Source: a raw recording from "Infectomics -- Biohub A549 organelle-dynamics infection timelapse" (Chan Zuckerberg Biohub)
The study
Live A549 human lung adenocarcinoma cells carrying fluorescent reporters were filmed on Mantis, a combined label-free and light-sheet microscope, in three conditions: uninfected, dengue virus (MOI 5) and Zika virus (MOI 5), with 81 fields each. The collection pairs label-free and fluorescence images of cells over time.

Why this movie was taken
It is one of the 81 uninfected control fields (well B2; no virus or vehicle added), not selected for any event. Left panel: fluorescence, green = CAAX-mScarlet (plasma membrane), magenta = H2B-IFP (nucleus). Right panel: label-free phase of the same field, one plane. No channel reports infection. 0.260 µm per pixel; 11 frames, 120 min apart, from 5 h to 25 h after the other wells were infected (taking the archive's hours post perturbation as the first frame). Fluorescence is a projection that may not span the cells' whole depth, reduced in size, shown at fixed contrast with gamma 0.7; the brightest parts can saturate. No correction for bleaching, drift or focus was added. Events shorter than 2 h can be missed. Fields of one well can overlap, so they are not independent replicates.

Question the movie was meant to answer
How do the shape, position, number and marker signals of uninfected cells behave over this period, as a reference for the infected wells?

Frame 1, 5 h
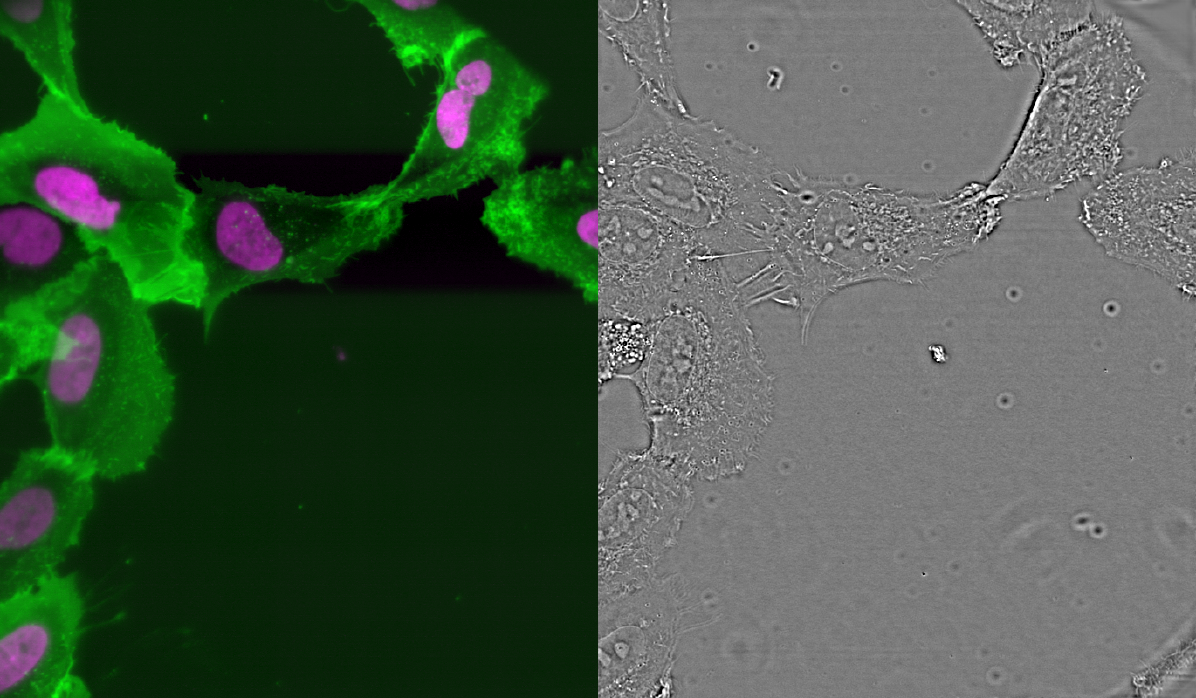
These A549 cells, an epithelial line from human lung adenocarcinoma, are in interphase, attached and spread as a loose chain around bare substrate, covering about a third of the field. The CAAX tail is prenylated and anchors mScarlet mainly in the plasma membrane, so it outlines ruffles, filopodia and contacts. H2B-IFP is built into nucleosomes and reports chromatin. Without label, dry-mass differences reveal nucleoli and granular cytoplasm.

Adherent cells like these normally extend actin-driven protrusions, grip the substrate through integrins, pull on neighbours and divide roughly once a day. With no virus added, this field asks how much movement, shape change, division and death occur anyway.

The nuclei are mostly smooth ovals with diffuse H2B, and none shows condensed mitotic chromosomes. One cell spans the gap between the left group and the upper right cell, its drawn-out ends suggesting tension or migration. Thin fibres at its left contact could be retraction fibres or filopodia. CAAX-rich membrane lies over one nucleus in the left group, so neighbours probably overlap. The upper right cell has two touching nuclear bodies, either a binucleate cell or a lobed nucleus, and one left nucleus is notched; such irregularities therefore exist without infection. A compact granular body at the left edge coincides with the CAAX-rich lobe that overlaps that nucleus and contains no fragmented H2B, so it may be the contracted end of a neighbour as readily as a dying cell. CAAX brightness varies between cells, probably through expression and membrane folding, although the uneven background limits comparison.

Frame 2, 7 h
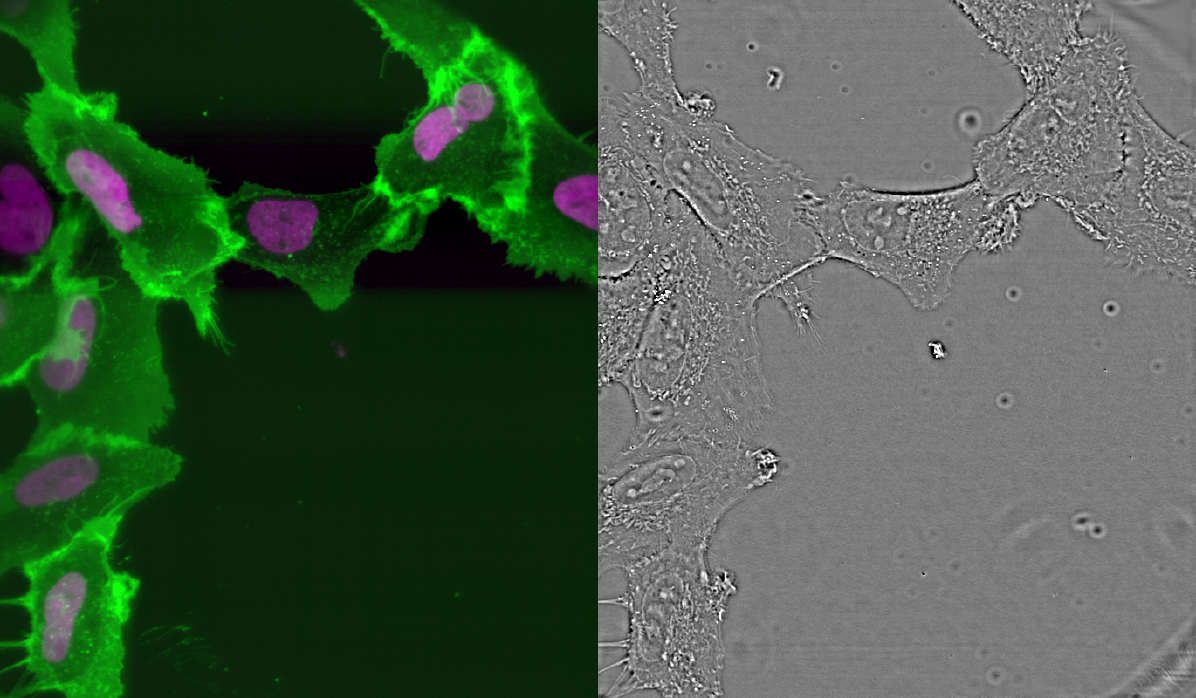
The cells are remodelling their edges and contacts while staying linked, as motile epithelial cells do when they face bare substrate. The bridging cell has pulled in its pointed lower-left tail, shortened, and pushed a broad lobe into the gap. Its nucleus has shifted toward the upper right cell, and its left neighbour has advanced into the vacated space. Actin polymerisation probably drives the lobe and myosin contraction the tail's withdrawal, while the smooth concave upper edge suggests tension between the two anchored ends.

The left neighbour now carries a CAAX-rich tuft of filopodia over the open area. Below it, one cell has extended a pointed protrusion and the lowest cell's nucleus has turned upright, with thin fibres behind it that may be retraction fibres. At the upper right, a cell has closed its gap with the cell containing two nuclear bodies, forming a CAAX-rich border where their membranes probably fold or overlap. Those bodies remain paired, and no nucleus shows mitotic condensation. The granular body at the left edge has given way to a flatter CAAX-rich lobe that now covers more of the neighbouring nucleus, with only a few granules at its border, so it was probably the contracted end of a living cell that has spread.

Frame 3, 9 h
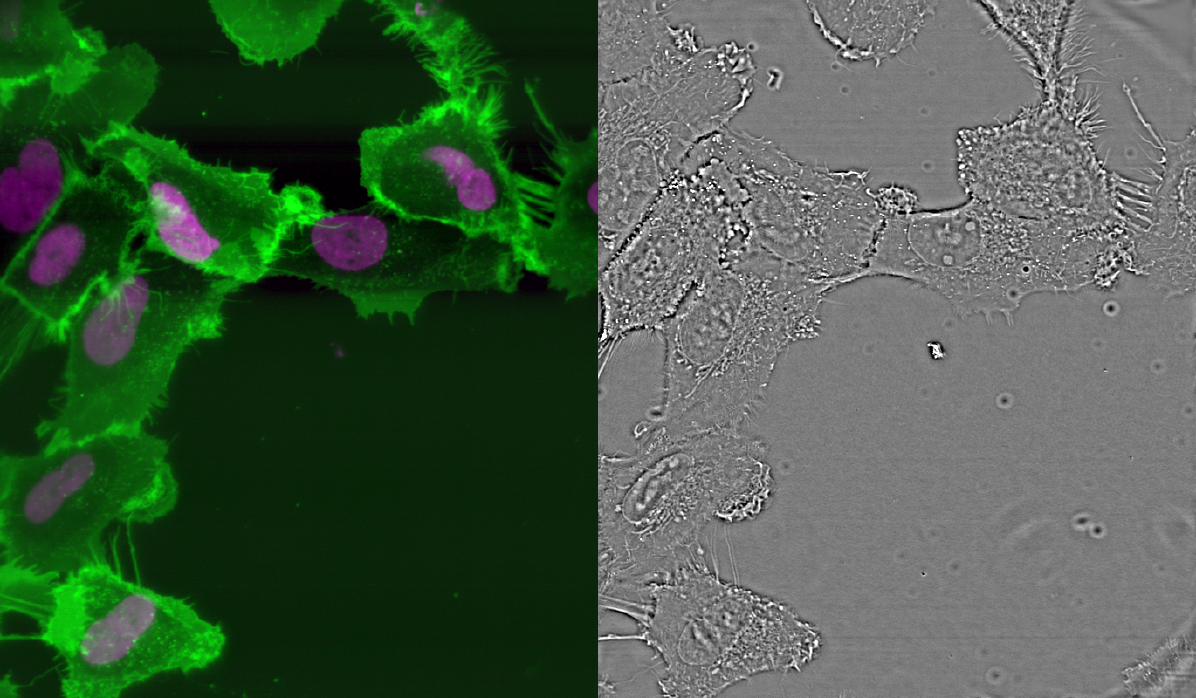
The cells are crawling and exchanging anchor points, so the chain holds while individual contacts open and close. The bridging cell has moved its body and nucleus further toward the upper right cell and now reaches along or beneath that cell's CAAX-rich lower edge, while its lobe has widened and bears short spikes, probably filopodia. Its left neighbour has followed and lost its filopodial tuft, which suggests that such protrusions are exploratory.

The border that closed at 7 h has partly reopened: parallel membrane strands span the gap, probably retraction fibres or stretched adhesions. The cell above has narrowed to a fibre-fringed stalk, consistent with withdrawal. The paired nuclear bodies have reoriented within the upper right cell but remain together. The lowest cell has advanced into the open area behind a ruffled front, trailing fibres.

More cell area now lies within the field at the left and top, most likely by migration across its edges, since no nucleus shows mitotic condensation, although a complete division between frames could be missed. One newcomer at the left, thick and granular with an intact oval nucleus, stands where the CAAX-rich lobe was at 7 h and is probably the cell that owned it.

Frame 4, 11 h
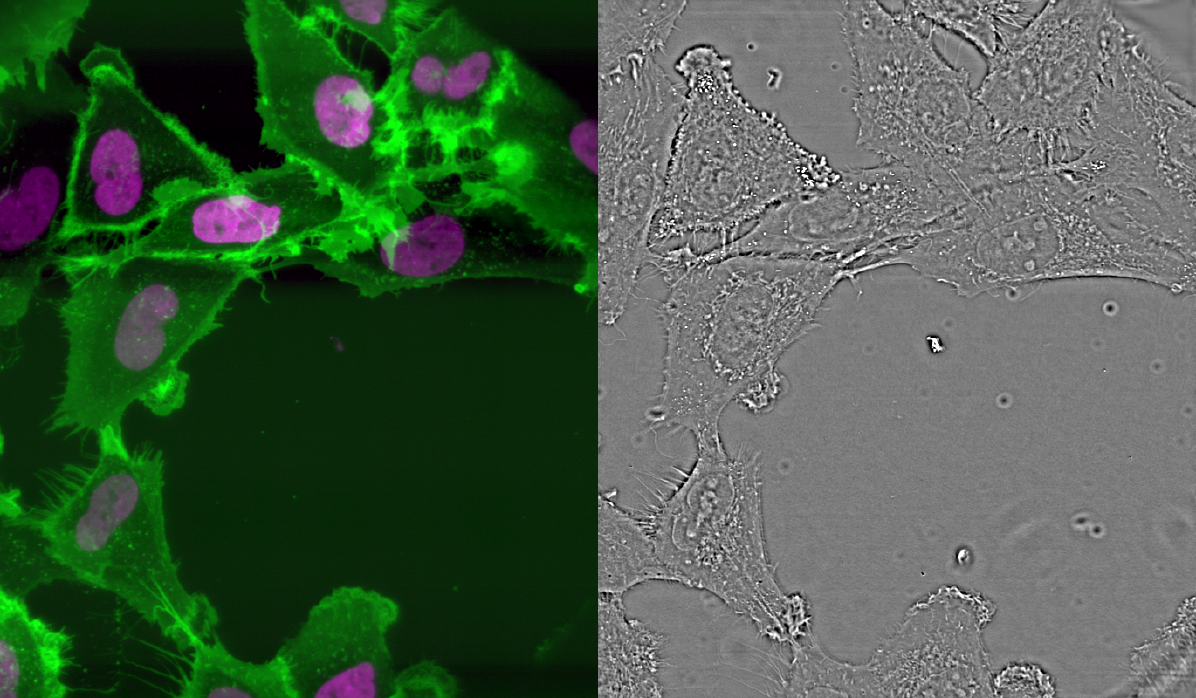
The cells have changed neighbours while spreading at much the same pace as before, and the upper group has packed together. A cell with a notched nucleus has come down beside the upper right cell, probably the one at the top edge at 9 h. The cell with paired nuclear bodies has moved upward, leaving CAAX-rich strands across the gap to the bridging cell, probably retraction fibres where adhesions resisted withdrawal. Its nuclear bodies still travel together, favouring one cell.

The bridging cell has moved further right and its spiked lobe has flattened into a taut edge. Its left neighbour, recognisable by strong H2B and a small nuclear bulge, has followed and stretched out, and CAAX-rich membrane now overlaps the bridging nucleus, suggesting crawling over or under. Above that neighbour a thick, triangular cell with an indented nucleus has taken the upper left, probably the granular newcomer of 9 h.

Below, one cell has narrowed and advanced, trailing fibres, while a ruffled front enters from the bottom edge; the lowest cell's identity is uncertain. More nuclei are in view, but without condensed chromosomes, so migration again best explains the gain.

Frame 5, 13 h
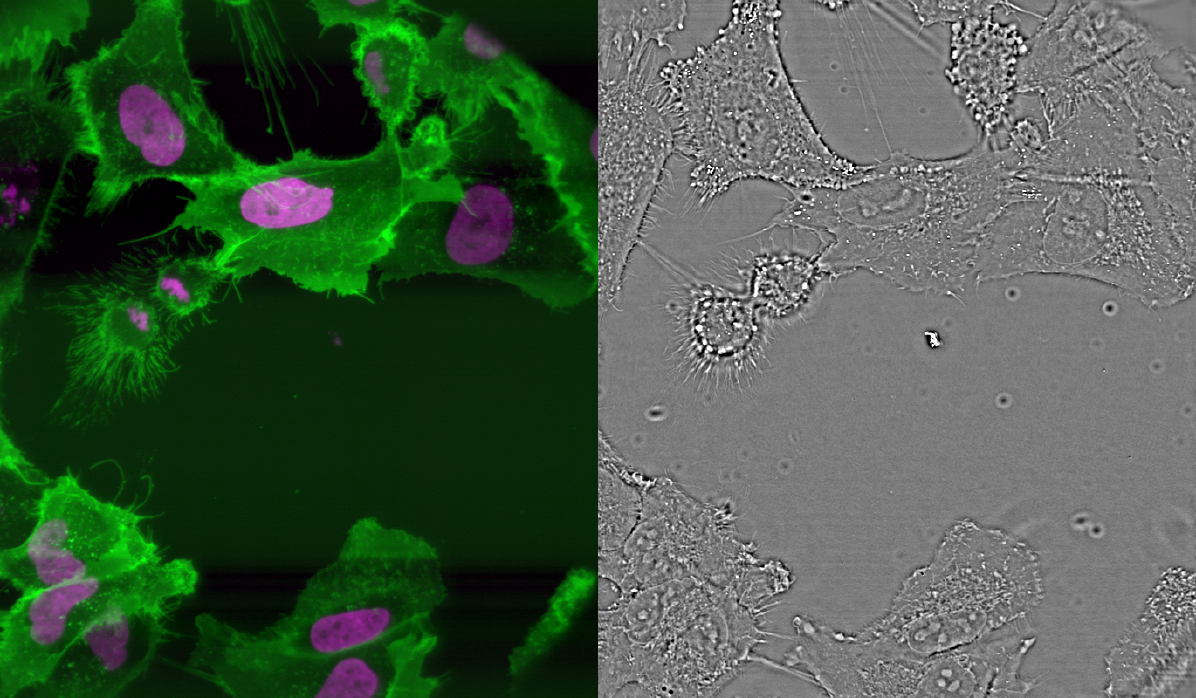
The first division in this field is under way. The cell below the bulge-nucleus cell was spread with diffuse H2B at 11 h and is now two small rounded bodies, each with a compact H2B bar, joined at a constriction. This fits late anaphase or telophase with cytokinesis underway; rounding and chromosome segregation all fell within 2 h. CAAX-rich retraction fibres radiate around the pair, probably retaining adhesions to the old footprint; in other cells these help orient the spindle and guide respreading. The parent's notched nucleus evidently did not stop it dividing.

Its rounding coincides with loss of its link to the cells below, so the chain has split, although those cells' own movement may contribute. The bulge-nucleus cell has spread a broad lamella into the open area. Above, a cell has withdrawn, leaving long retraction fibres, and a compact, ragged-edged cell remains, of uncertain identity. At the left edge, H2B is clumped: early mitosis or nuclear fragmentation, unresolved here.

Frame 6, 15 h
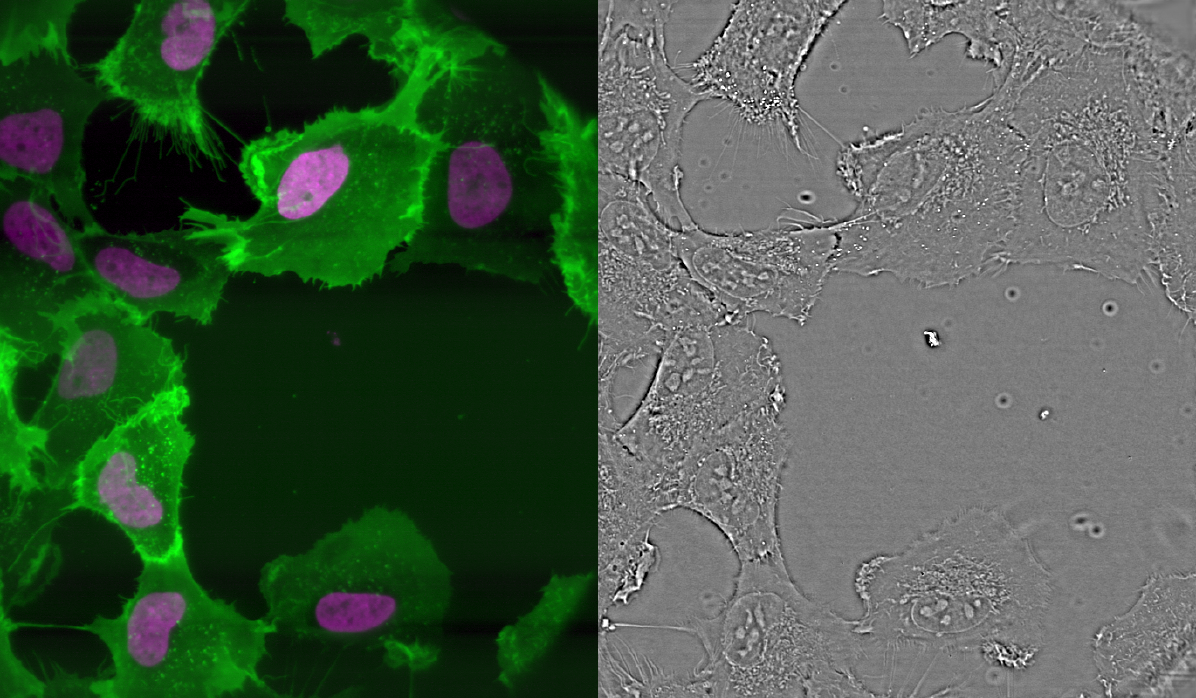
The two halves of the dividing cell have left mitosis and spread: neither rounded body remains, and flattened cells with smooth, diffuse H2B occupy their place. The cell now touching the bulge-nucleus cell through a CAAX-rich, fibre-fringed contact is probably one daughter, its nucleus lying about 10 µm from the upper rounded half. The dim-nucleus cell just below is probably the other: its nucleus lies about 18 µm from the lower half, its cell covers the area that the fibres had marked, and both nuclei (about 200 and 210 µm²) are smaller than the parent's 260 µm². Chromatin decondensation and integrin-based respreading therefore fit within 2 h, as expected after a normal division.

The chain split at 13 h has closed again. The lower-left group has advanced upward, led by its lobed-nucleus cell, and with the respreading cells it forms a continuous border along the open area. The clumped H2B at the left edge is gone and two smooth nuclei of closely similar size and H2B signal lie there, which favours a second mitosis over fragmentation, though newcomers crossing the edge would look the same.

Above, the triangular cell at the upper left has withdrawn upward, trailing retraction fibres and losing its contact with the bulge-nucleus cell, which has shifted right. The compact ragged-edged cell is no longer identifiable.

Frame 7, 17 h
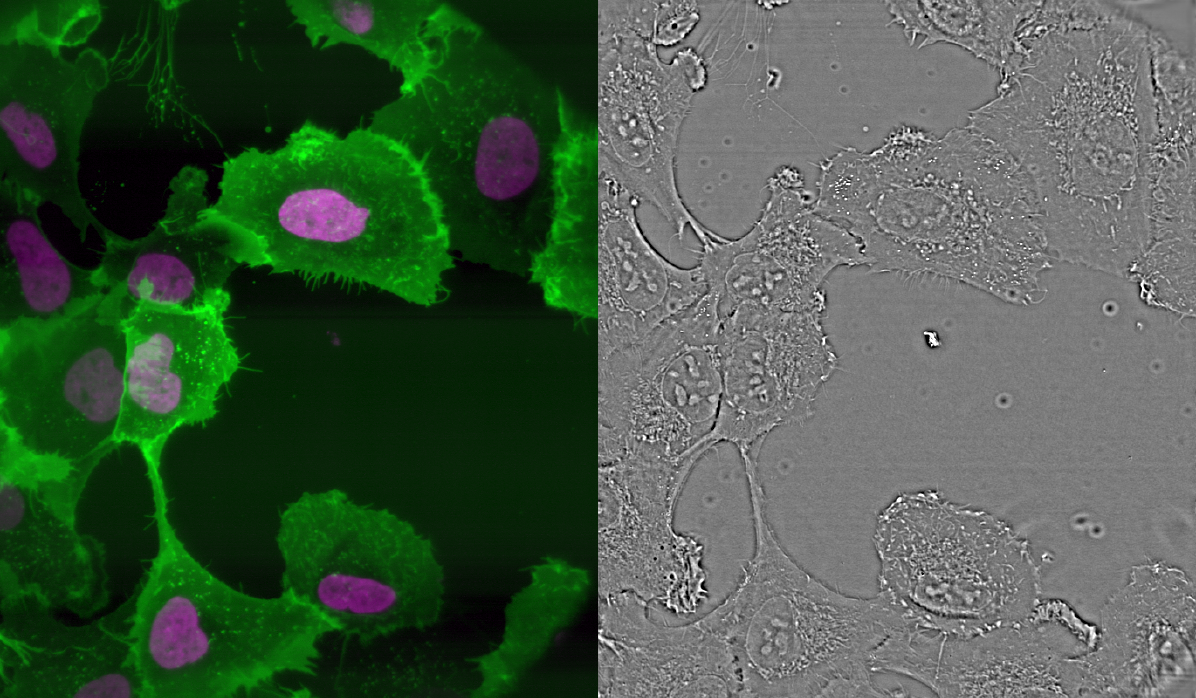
The lobed-nucleus cell is now squeezing past its neighbours instead of holding its place in the chain. Its bilobed nucleus and CAAX puncta, probably endosomes, identify it: it has moved up by about 30 µm beside the dim-nucleus cell, and the two meet at a straight border. Its CAAX-rich front overlaps the nucleus of the cell above, which has become shorter and rounder, perhaps through crowding.

Its broad link to the cell below has thinned to a long tether without breaking. Adhesion there has probably held while the cell body pulled away; the cell below tapers into the tether but spreads at its other side.

The bulge-nucleus cell has turned: its nuclear bulge now points right, and it has withdrawn its upper arm and extended a broad sheet along the open area. The triangular cell that was withdrawing at the upper left has left the field, leaving beaded retraction fibres. The lowest free cell is more compact, but its H2B is uncondensed, so nothing shows mitotic entry. In phase, the prominent ruffle below it belongs to another cell, which carries CAAX puncta but almost no outlined membrane, so a barely labelled cell is already entering from the bottom edge.

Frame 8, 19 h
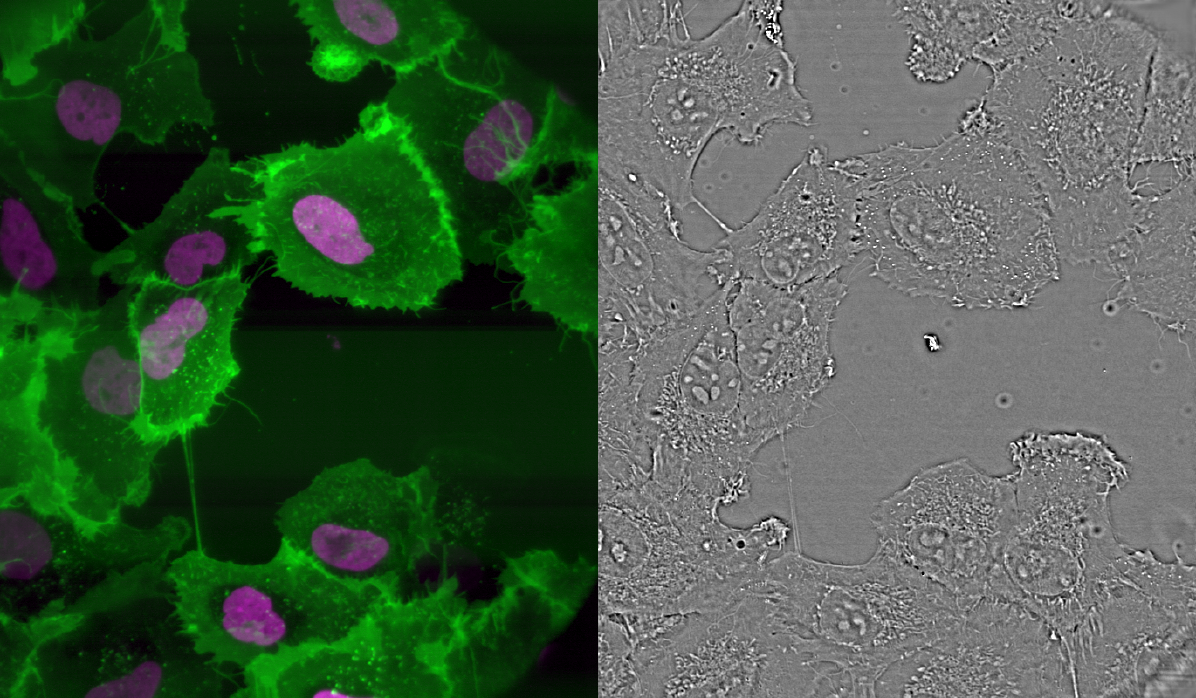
The long tether has drawn out to a few fine, CAAX-labelled strands that still join the lobed-nucleus cell to the cell below. Both cell bodies have pulled their cytoplasm back: the upper has a blunt, CAAX-rich end, the lower a broad, smooth concave edge. Contraction probably outpaced adhesion release, turning a cytoplasmic arm into retraction-fibre-like strands. The bilobed nucleus has tilted and lengthened with its cell, showing that it deforms without fragmenting.

The weakly labelled cell has climbed from the bottom edge to press against the right side of the formerly free lowest cell. Phase shows its nucleus, nucleoli and a broad ruffled front, yet it carries only faint CAAX puncta and almost no H2B signal. It probably expresses both reporters weakly, so H2B counts can miss living cells and areas that look bare in fluorescence need checking in phase.

At upper left, a cell has advanced into the gap left by the departed triangular cell, trailing a thin strand. No nucleus shows mitotic condensation.

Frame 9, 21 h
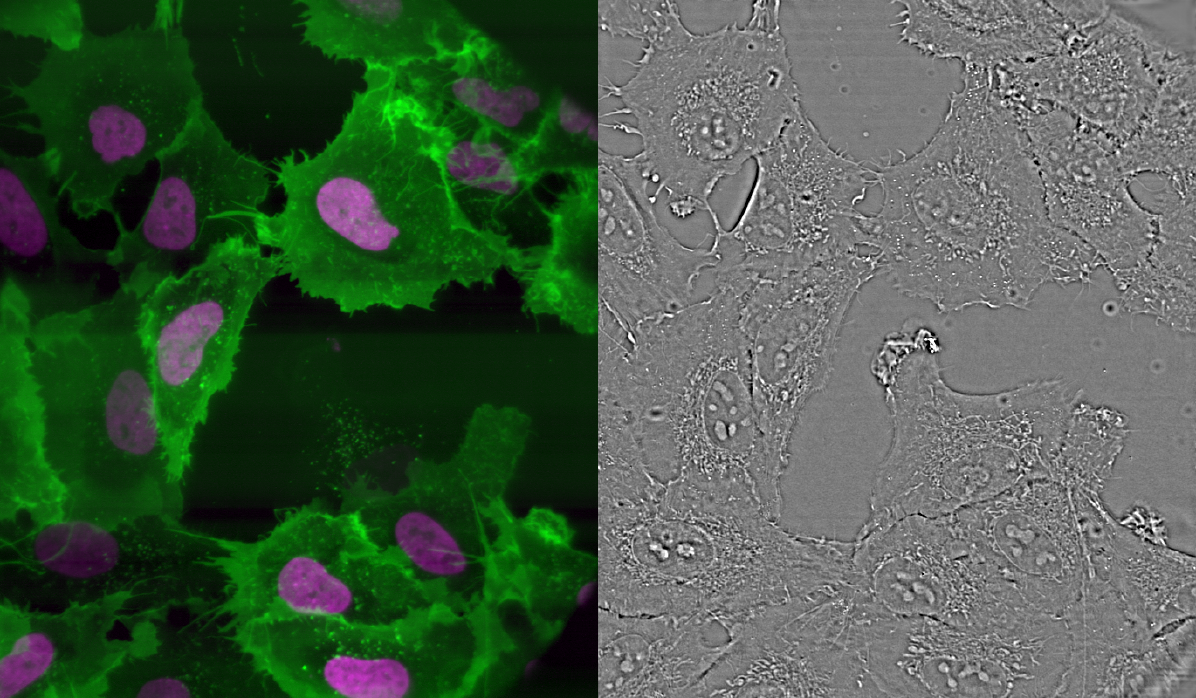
The former bridging cell, to the right of the bulge-nucleus cell, has probably divided unseen since 19 h. Its single large nucleus (about 270 µm²) has been replaced by two smaller, irregular ones (about 160 and 180 µm²), each with roughly half to two thirds of its H2B signal, in cells that phase shows separated by a border. Rounding, segregation and respreading can fit within one interval, so such a division leaves only its daughters; a neighbour's arrival is possible but would not explain why both nuclei are smaller and dimmer in total.

The weakly labelled cell has crawled past its neighbour and taken over much of the open area, confirming that it is living and motile. Phase shows its broad body, nucleus and a ruffled tip, while its CAAX puncta have moved with it and its H2B stays barely detectable. The formerly lowest free cell, probably the one now to its right, has apparently changed places with it and sends out a blunt protrusion.

The tether has gone, so its strands broke or were withdrawn. The lobed-nucleus cell has stretched into a spindle and its nucleus is now bean-shaped, suggesting that its lobing partly reflects cell shape. The bulge-nucleus cell has pushed an arm upward, leaving a taut concave edge, while its broad left contact has narrowed to a fibre-bridged junction. No condensed mitotic chromosomes are visible.

